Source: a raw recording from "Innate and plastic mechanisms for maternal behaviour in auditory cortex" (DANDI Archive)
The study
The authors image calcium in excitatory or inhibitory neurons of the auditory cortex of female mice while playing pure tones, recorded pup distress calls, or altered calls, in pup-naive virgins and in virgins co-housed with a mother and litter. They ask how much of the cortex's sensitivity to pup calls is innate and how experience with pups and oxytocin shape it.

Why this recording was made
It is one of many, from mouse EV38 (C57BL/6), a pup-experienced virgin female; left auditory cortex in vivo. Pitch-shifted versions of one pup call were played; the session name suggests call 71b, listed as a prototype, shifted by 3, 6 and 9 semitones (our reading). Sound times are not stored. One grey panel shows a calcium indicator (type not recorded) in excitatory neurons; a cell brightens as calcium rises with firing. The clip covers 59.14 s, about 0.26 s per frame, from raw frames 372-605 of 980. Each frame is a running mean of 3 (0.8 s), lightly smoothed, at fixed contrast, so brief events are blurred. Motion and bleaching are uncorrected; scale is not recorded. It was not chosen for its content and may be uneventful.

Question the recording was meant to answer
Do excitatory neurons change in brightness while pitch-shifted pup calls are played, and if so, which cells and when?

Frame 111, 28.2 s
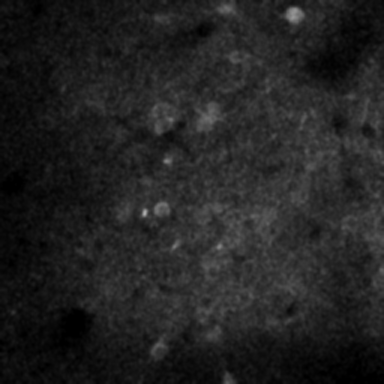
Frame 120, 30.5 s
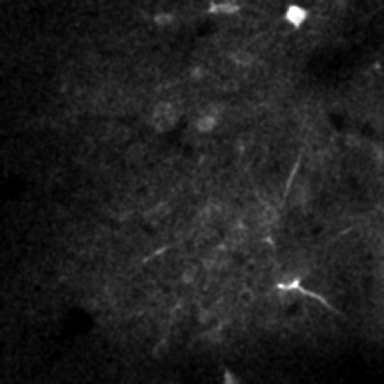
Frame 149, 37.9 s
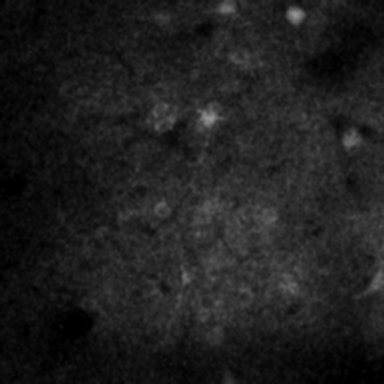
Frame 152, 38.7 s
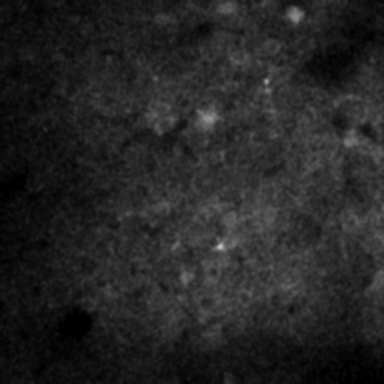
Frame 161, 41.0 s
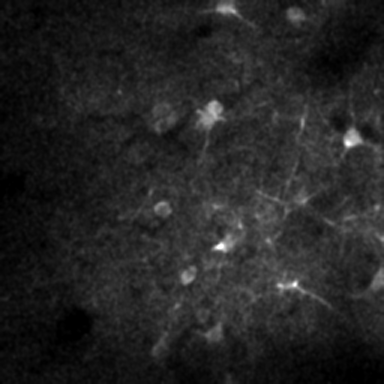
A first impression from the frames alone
The same three-spot pattern returns at 28.7 s and 59 s, three neuropil cycles apart, but not as a full set on the other sampled cycles. Frames: at 28.2-28.7 s and again at 59.1 s, three separated spots light together at matching positions while most somata are quiet. The central spot also joins the rises near 8, 38.9 and 49.4 s, and the left-central spot is faintly present near 38.7 s. The uppermost spot is obvious only at 28.2-28.7 and 59.1 s. Inference: if each neuropil rise marks a sound, the fine-process pattern could carry the identity of the pitch-shifted call, with the same version played on cycles 3 and 6, even though somata show little consistent response. Two occurrences are few, and the spots start slightly before the 28.7 s peak, so chance or ongoing activity is possible.

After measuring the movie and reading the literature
Same tiny spots light on two sound cycles
In a mouse's hearing cortex, two tiny bright points, probably nerve-cell branches, lit up strongly together on two of six beats that are very probably sound presentations, but this clip cannot show whether the same sound was played on both.

First, what could not be done. The claim that one pitch-shifted call was played at both times needs the playback order, or all 24 trials. Neither was available, and the nearest substitute came out at chance: among 46 separate sites, 11 have their two strongest cycles three apart, with 9.2 expected (p=0.31).

The spots are real. They reappear at the same places in frames 111-113 and 230-232, with drift under about 0.6 pixel. They are the size of processes rather than cell bodies. Only two of the three recur selectively. The top spot lights strongly on cycles 3 and 6 of six. The left spot does too, but also on cycle 4. The central spot is stronger on cycles 4 and 5. A weak joint event occurs on cycle 1, and a bright fourth spot appears only on cycle 3. The two selective spots have correlated time courses (0.73) and may share a neuron or an input, although no link is visible. Their coincidence across cycles has p=0.21, before allowing for having been picked by eye.

The field rises are very probably sound responses. They follow a 40-frame clock with the same phase in 4 of 6 movies, from four mice; 2 of 6 do not show it. That the clock is playback is inferred.

Some evidence favours a rotation of three sounds. The session name lists three shifts. Pairing cycles three apart has median rank 1 of 15 in this movie, 2-2.5 without the spots, and lower off phase. Response size follows one three-step order in both other pitch-shift movies (joint p 0.0002-0.04 by measure, post hoc). Other evidence is against. This movie's response size has no such order (p 0.13-0.93). Its most similar pair is usually 3 and 4. Strict pattern tests give p=0.09, 0.16 and 0.23 in the three pitch-shift movies, and EV42's pattern ranking is no better than off phase.

The idea that fine processes carry identity while somata do not was tested and not supported: 8 of 25 small and 7 of 25 large sites pair at lag three.

Averaging cannot copy spots across 117 frames, but an excerpt of 6 of 24 trials can make chance look like a rule, and it cuts cycle 6 short. I commit to sparse, variable, sound-locked activity in fine processes (60%). Neighbouring boutons with different sound selectivity are already in print (PMC5614559), so the favourable reading would be a new case of a known kind.

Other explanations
1. Same pitch version on cycles 3 and 6, with the spots selective for it (about 22%). Evidence above; needs playback order or all 24 trials; neither available.
2. Fine processes carry identity while somata do not. Tested and not supported: lag-3 top-two pairs in 8 of 25 small sites and 7 of 25 large sites (5 expected in each); lag-3 rank 1 and 3. Bright somata also join EV42's strong cycles.
3. Top and left are one neuron or share an input (about 40%, overlaps the others). For: correlation 0.73 and each appears in the other's seed map. Against: left fires on cycle 4 without top; no connecting process is visible in the seed maps.
4. Ongoing network state rather than sound (about 15% for the spots). For: off-phase field rises near 10.2, 23.8 and 35.3 s, and a fourth spot leading the field. Against: shared phase in 4 of 6 movies.
5. Artefact of motion, repeated frames, averaging or excerpting (about 3%). Motion and repeated frames excluded. A 3-frame mean and 0.9 px smoothing blur timing by about one frame but cannot copy a spot across 117 frames. The excerpt (6 of 24 trials) can make a chance coincidence look like a rule, and it cuts cycle 6 during its rise. A single optical plane cannot show where the processes come from.

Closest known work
Nearest: PMC5614559 (opened in passages): individual thalamocortical boutons in mouse auditory cortex differ in frequency selectivity from their neighbours. Same: small neighbouring structures responding to different sounds. Differs: thalamic axons, tones, known stimulus times. Left as new: only a possible case in cortical excitatory processes with pitch-shifted pup calls, seen on 2 of 6 cycles.
PMC5928246 (opened in passages): sound-evoked calcium transients in dendrites of single labelled auditory-cortex neurons, and single-spine transients. Differs: no pitch-shifted calls.
PMC4697675 (opened): local populations fall into few activity states grouping sounds, citing Bathellier 2012 (not opened). Differs: population abstract and model.
PMC9233502 (opened in passages): L2/3 dendrite imaging with conditioned tones. Differs: learning.
PMC8387235 and PMC13321355 (opened by keyword): related maternal studies; no passage on pitch-shifted two-photon imaging found.

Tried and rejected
Whole-map correlation: lag-3 mean 0.085 against 0.083 (lag 1) and 0.111 (lag 2), so no global lag-3 pattern. Low-threshold site counts gave nearly as many off-phase sites as on-phase and were discarded. A check's first-rank result in EV30 did not survive parameter variants. Top-two-cycle counts: at chance. Small against large sites: no difference. Amplitude order off phase: EV42 p 0.13-0.8 at shifts of -8 and -12; EV30 has no earlier window; a shift of -4 still shows the order because its window overlaps the response. The tempo movies are weak controls: their number of sounds is unknown, and of the two testable only NV120 is phase-locked. A check's output was cut short, so the comparison was rerun in a check.

